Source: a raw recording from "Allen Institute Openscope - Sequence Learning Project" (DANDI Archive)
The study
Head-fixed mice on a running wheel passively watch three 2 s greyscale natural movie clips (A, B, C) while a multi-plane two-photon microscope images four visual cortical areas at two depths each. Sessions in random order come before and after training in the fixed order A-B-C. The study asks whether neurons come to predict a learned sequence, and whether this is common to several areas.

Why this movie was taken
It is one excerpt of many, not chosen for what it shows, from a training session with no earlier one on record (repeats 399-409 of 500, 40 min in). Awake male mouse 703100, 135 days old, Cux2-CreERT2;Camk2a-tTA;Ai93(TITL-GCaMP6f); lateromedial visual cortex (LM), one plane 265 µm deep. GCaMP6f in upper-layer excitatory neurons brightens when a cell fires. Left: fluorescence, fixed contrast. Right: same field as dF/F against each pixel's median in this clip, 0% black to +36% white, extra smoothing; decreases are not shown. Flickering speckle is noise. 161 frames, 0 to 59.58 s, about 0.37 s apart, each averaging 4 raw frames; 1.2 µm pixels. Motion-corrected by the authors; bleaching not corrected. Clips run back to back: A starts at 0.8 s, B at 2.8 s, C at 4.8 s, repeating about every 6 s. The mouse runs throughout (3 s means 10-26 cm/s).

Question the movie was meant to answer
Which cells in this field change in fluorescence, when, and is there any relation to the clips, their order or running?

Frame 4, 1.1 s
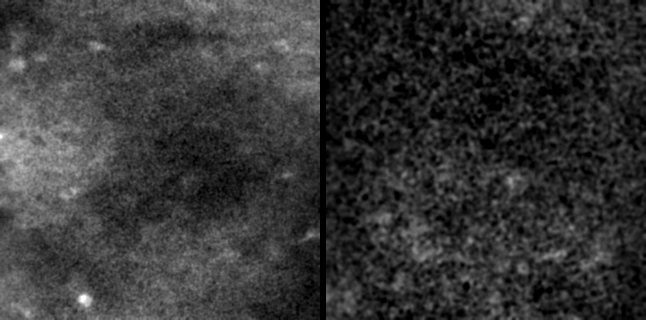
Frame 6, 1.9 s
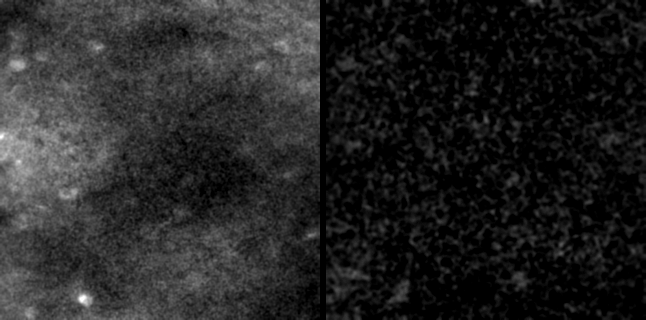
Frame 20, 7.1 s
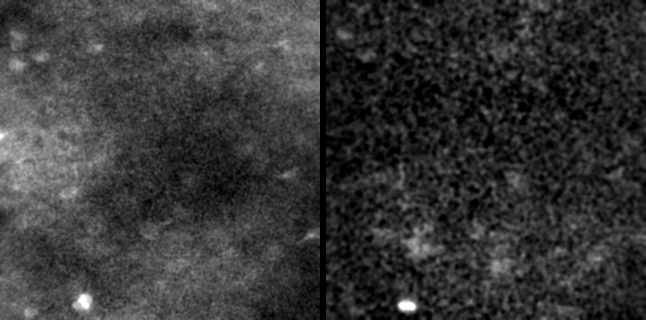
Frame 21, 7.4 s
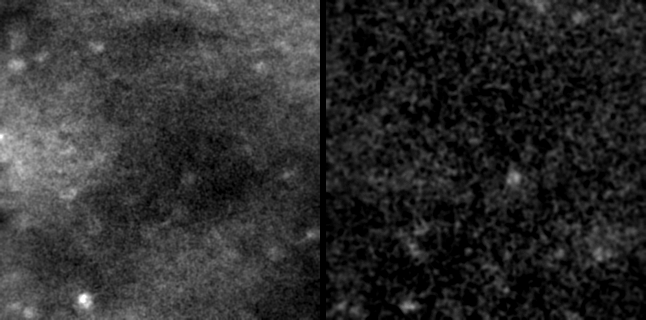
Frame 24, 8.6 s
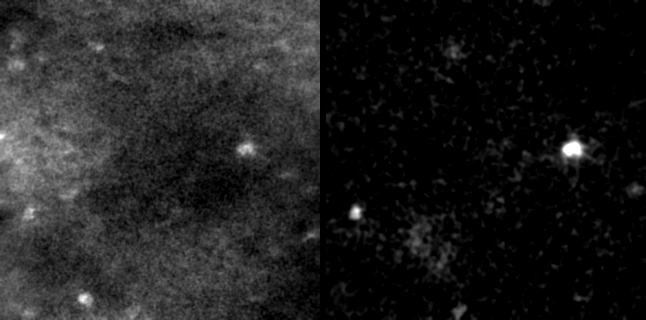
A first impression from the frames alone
A cell that marks the end of a clip (C often, B sometimes) rather than one clip. The frames show a separate flash abutting the brightest soma at 6.7-7.1, 18.6, 30.5, 49.2 and 55.1 s around C-to-A, and at 16.8 and 28.7 s around B-to-C. The notes count eight of ten C-to-A changes, with 37.2 and 43.2 s skipped. The brightest soma bursts at 38.7 s without it, so the two can be told apart. Late image content shared by C and B, a clip-change signal and anticipation of the next clip all remain possible. It does not flare at A-to-B, which argues against a generic change signal. The summary's report of similar firing in random order favours clip content or clip end over expectation of A.

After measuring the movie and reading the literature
One cell fires late in two movie clips
A neuron in a mouse's higher visual cortex often lit up around the end of film clips B and C (33 of 51 times over three days) but never at the end of clip A (0 of 27), even when the clips came in random order, so it probably responds to something shown late in those two clips and does not signal that any clip is ending.

Tests that could not be run come first. The clips, full-rate data, all 500 repeats and a pre-training random session were not available, so what drives this cell is inferred.

The flash under the brightest soma is real and comes from a separate source: a crescent about 20 µm wide whose halves rise together (r=0.96) and only partly follow the neighbour (r about 0.4). Regressing out the neighbour's rim, neuropil, field brightness and a focus proxy leaves it almost unchanged (r=0.98); the landmark match is the same in event and other frames.

In this movie it fires late in C on 7 of 9 scored passes (8 of 10 with the first peak), late in B on 5 of 10, two strongly, and late in A on 0 of 10. Two other movies show the same field 4 and 8 days later (landmark r=0.77 and 0.59). On training day 3 the counts are C 8/10, B 4/10, A 0/9; in random order C 5/7, B 4/5, A 0/8, grey 2/9. Together, B or C 33/51 and A 0/27. The random-order C count includes clips disturbed by a burst of the neighbour. Without them B/C still exceed the rest (7/9 against 1/15, p=0.0008). One grey response (3.8 SD) and one missed C-to-A stay unexplained. Movies of three other mice showed no such spot, but they are from other areas.

A general end-of-clip signal should follow A too, and does not. Expectation of a particular next clip fits poorly: in random order the cell fires before A, B or grey, and the end of A is silent. That session follows training, so a persisting expectation is not excluded.

Timing is less certain than I first wrote. Half-rise is at a median of 1.57-1.61 s into a 2 s clip, but 1.73-1.87 s for C in random order. Each frame averages 0.37 s. Before the change, 27 of 33 responses are already up if times mark the middle of a frame, 11 of 33 if they mark its start; A is 0/27 either way. Averaging can blur a lead but cannot create selectivity for B and C. An offset response specific to B and C remains possible. Single-plane imaging and the minute-long excerpts could not produce clip selectivity in three sessions, though they limit counts, and axial motion is tested by proxy only.

The simplest account is that late B and late C each contain something that drives this one cell. The nearest paper opened (PMC8397750) shows brief, precisely timed, gain-variable episodes to natural movies in V1. New here is only one LM example across two clips that survives random order. No source paper was found. The observation stands; "marks the end of a clip" does not.

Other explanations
1. Offset or change response specific to the last images of B and C: not excluded, because the lead before the change is near the frame length and depends on the time-stamp convention (11/33 or 27/33). About 0.10.
2. General clip-end or clip-change signal: against, A 0/27. About 0.03.
3. Expectation of the next clip: against, it fires whatever follows in random order, and the end of A, equally predictive in training, is silent. Not closed, because that session follows three training days and no pre-training session is available. About 0.06.
4. Bleed from the bright soma, axial motion or saturation: against, fixed separate footprint; landmark match is the same in event and other frames (0.769/0.764, 0.804/0.802, 0.730/0.730) and unrelated to the signal (r -0.04 to 0.08). This is only a proxy for axial motion. Bleed does occur during the neighbour's 5 s burst in 676, where C counts are unreliable and one grey count is explained. About 0.03.
5. Field-wide or neuropil clip locking: present (main, far field A -10.6%, B +1.6%, C +7.3%; ring -6.9, +3.0, +6.4) but smaller than the cell (-15.1, +26.7, +50.1). In random order the ring is -2.9% (B) and +0.4% (C), the cell +49.8±25.3% and +32.7±12.3%. About 0.02.
6. Running or arousal: 3 s mean speed unrelated (rho -0.11 to -0.28, p>0.2); pupil unavailable. About 0.01.

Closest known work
Nearest: PMC8397750 (opened; Xia et al. 2021): mouse V1 L2/3 neurons answer repeated natural movies with sparse episodes, precise in time but variable in gain across weeks, each episode varying on its own. Same: fixed moments, variable size, several days, several episodes in a cell. Differs: V1, movie clips without this A-B-C training or random order. What is left as new: one LM cell whose two episodes sit late in two different short clips and persist when clip order is random.
PMC10619982 (opened): visual neurons have several movie-fields per cell (6.3 on average in AM-PM, 10.4 in V1) and stay selective when frames are scrambled. Same: several preferred moments. Differs: one long movie; no LM result in the passages read; no clip boundaries.
PMC10849505 (opened): trained ABCD sequences of brief images in V1 L2/3; raised activity when an expected element is omitted, little for substitutions. Differs: V1, different stimuli; its omission response is not the pattern here.
PMC8397766 (abstract only): V1 responses to natural movies drift across sessions.
PMC11933010 (abstract only): collicular clusters by natural movie response profile.

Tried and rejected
Soma bleed, in-plane motion, a focus proxy, neuropil and running as main causes. A slow gain linking B and C: no correlation of B with the next C (rho -0.12, 0.32; p>0.36) or C with the next B (rho -0.23, 0.40; p>0.28), n 9-10. Different latency in B and C: p=0.12. 6 s locking is weak (R=0.67, p=0.014 main; R=0.45, p=0.16 day 3), while 2 s locking is strong (R=0.97, 0.95). A field scan found this pattern only at this spot in each LM movie (33, 32, 16 spots), so it detects the visible case; its V1 part failed and was rerun in a check.
Unexplained: a 3.8 SD grey response at 32.9 s in random order (next clip C), and a C-to-A miss (0.2 SD) at 34.9 s.

